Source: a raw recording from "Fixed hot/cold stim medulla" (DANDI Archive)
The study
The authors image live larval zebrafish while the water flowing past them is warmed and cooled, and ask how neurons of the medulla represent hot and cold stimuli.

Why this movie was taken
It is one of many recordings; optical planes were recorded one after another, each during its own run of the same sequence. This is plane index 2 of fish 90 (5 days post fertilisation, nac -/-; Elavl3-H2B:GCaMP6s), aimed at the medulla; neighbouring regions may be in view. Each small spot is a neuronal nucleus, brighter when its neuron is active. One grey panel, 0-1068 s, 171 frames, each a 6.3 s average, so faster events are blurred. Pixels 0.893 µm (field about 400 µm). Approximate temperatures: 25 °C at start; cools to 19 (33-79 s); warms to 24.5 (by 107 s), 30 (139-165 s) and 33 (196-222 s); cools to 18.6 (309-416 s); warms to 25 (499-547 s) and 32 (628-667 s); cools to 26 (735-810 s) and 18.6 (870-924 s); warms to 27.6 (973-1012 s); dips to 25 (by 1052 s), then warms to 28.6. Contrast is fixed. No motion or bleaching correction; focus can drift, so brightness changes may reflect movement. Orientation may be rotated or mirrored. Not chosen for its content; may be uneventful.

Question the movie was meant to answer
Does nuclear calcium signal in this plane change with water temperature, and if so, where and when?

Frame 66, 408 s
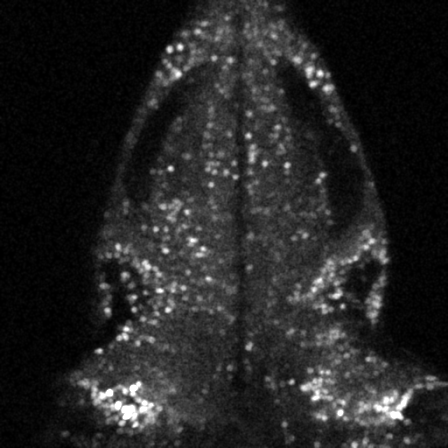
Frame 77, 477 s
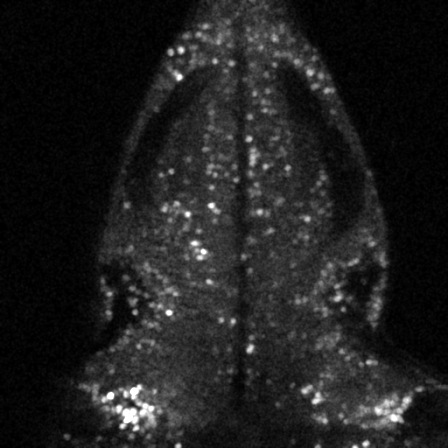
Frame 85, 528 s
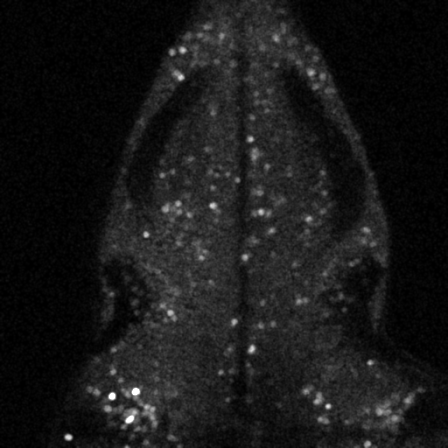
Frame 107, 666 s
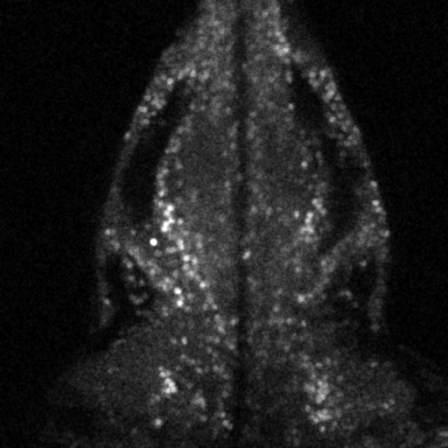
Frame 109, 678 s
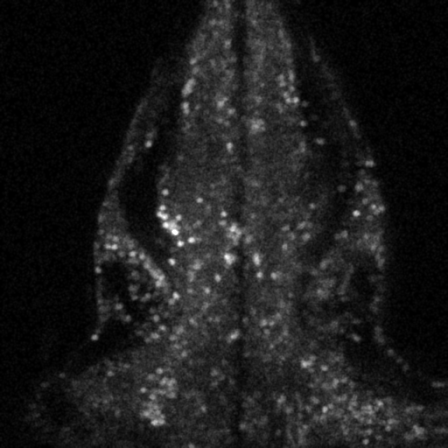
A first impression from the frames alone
Cold signal splits into adapting cavity linings and more sustained paramedian rows. Frames: in both plateaus near 18.4 °C the linings peak as cooling ends and then fade, while paramedian rows keep most of their signal until rewarming. Established: nuclear GCaMP6s decays over seconds, faster than this decline, and constant temperature excludes thermal dimming. Inference: phasic and tonic cold channels in parallel. Recurrence strengthens it; slow drift weakens it.

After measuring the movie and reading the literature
Cold responses fade faster beside hindbrain cavities
In one recording of a young zebrafish's hindbrain, cells beside two lateral cavities lost more of their cold response during steady cold than cells near the midline, but the two groups overlapped and focus drift could not be fully excluded.

Two tests that would settle the cause cannot be run: there is no structural channel to fix the focal plane, and cooling rate was never varied to one endpoint. The cell-level difference also failed to appear in full in any of the 5 other movies.

Within this movie the fading is there. During steady cold near 18.4 °C, 58 of 74 cold-responsive nuclei lining two lateral cavities fell below 0.8 of their early brightness, against 26 of 77 paramedian nuclei. In the second plateau it was 47 of 72 against 16 of 71. Median late/early values were 0.63 and 0.86, then 0.74 and 0.86; both sides agreed, and cells kept their ranking between plateaus (rho 0.59), including within each zone (0.56 and 0.36). Background subtraction, brightness matching, saturation exclusion, moved regions and ungated cells leave the gap in place. Temporal averaging, smoothing and contrast do not explain a regional difference lasting a minute.

Focus remains the chief danger. The plane shifts grossly with temperature, and lateral drift between windows reached 2.7 px. Texture was preserved alike in both zones and spots did not widen, but lining spots were re-found less often (69% against 82%). At constant 25 °C a comparable interval, with more texture change, did not dim the linings (1.19, rows 1.28). That control is limited, since nuclei were dim and drift ran differently.

The interpretation needs narrowing. Late/early ratios form one continuous distribution related to distance from the midline (rho about -0.4). The linings keep about 0.4-0.5 of their increment, and many row cells fade too. This is a gradient, not demonstrated phasic and tonic channels. Adaptation of firing is inferred; where it arises is untested.

Other fish help little. In fish 88 plane 6 the linings flare and fade with cooling, but so do broad paramedian cells (p = 0.71, 0.19); only a narrow row chosen afterwards differs, in one of two plateaus. Fish 73 goes in the same direction regionally, fish 88 plane 15 does not. The same fish's other plane and fish 71 cannot test it.

The record reports no result and no source paper was found. The nearest opened paper shows transient and steady cold coding in fly sensory neurons. What is left as new is a spatial gradient in one plane of one fish: probably neural, worth a calibrated repeat, and unproven as an organising rule.

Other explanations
1. Differential axial drift. For: plane shifts grossly with temperature, image correlation declines through plateaus, lateral drift is 2.7 and 1.0 px, and fewer lining than row spots are re-found (69% v 82%). A thermal drift could repeat and so mimic recurrence and rank preservation. Against: early-late texture correlation is alike (0.84 v 0.85; 0.93 v 0.90) and lining spots do not widen. At constant 25 °C (frames 89-92 to 99-102), with worse texture correlation (0.62, 0.58), linings brightened 1.19 and rows 1.28, so that drift did not dim linings; it ran a different way and from dim nuclei, so this is limited. About 18% as main cause.
2. Indicator kinetics or expression. For: brighter cells fade more (rho about -0.2). Against: gap survives brightness matching and saturation exclusion. The first reader's claim that H2B:GCaMP6s decays faster than this was not measured at 18 °C. About 9%.
3. Behavioural state changing in the cold: not testable; about 11%.
4. Bleaching: strong recovery in plateau 2 argues against; about 2%.

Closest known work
Nearest opened: PMC9358291 (passages). Drosophila larval cold neurons fire a transient and a steady component; same: adaptation towards a steady cold response. Differs: peripheral insect neurons, and slow cooling of about 0.1 °C/s, near the rate here, gave no distinct peak. Left as new: only a graded lateral-medial ordering of cold persistence in one larval zebrafish hindbrain plane. PMC10624821 (abstract only): transient ON responses to temperature change in fly projection neurons. PMC13171105 (opened): mouse cold-selective lamina I neurons; says only that Trpm8 afferents were likely adapted at 25 °C. PMC9831669 (opened): mouse spinal cold neurons with cited rapidly adapting inputs. PMC5214752 (opened): spinal preparation; nothing retrieved on cold adaptation. PMC5025543 (opened): cold as a behavioural stressor in larval zebrafish, no neural recording. From memory, leads only: larval zebrafish heat studies with adapting and sustained hindbrain cells; mouse spinal imaging of rapidly adapting cooling responses.

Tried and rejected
Indexing error stopped plateau 2 in a check (redone in 20); a missing file stopped part of a check (redone in 29). Two-cluster reading: rejected by BIC. Sole causes not favoured: focus, brightness and haze (29), saturation and region placement (37). A lining/paramedian rule across fish: not upheld per cell in fish 88 plane 6 and absent in fish 88 plane 15. First cooling (33-79 s): no plateau, another plane, not used. Lining decay tau 65 ± 30 s is from one plateau's mean; the row decay could not be fitted.
Raw-data handling: the 6.3 s averages hide fast events but cannot make a minute-long regional difference; 0.8 px smoothing, resizing and fixed gamma contrast act alike on both zones, and clipping was checked. Missing motion correction matters most. There is no projection and the excerpt omits only the final 11 raw frames.

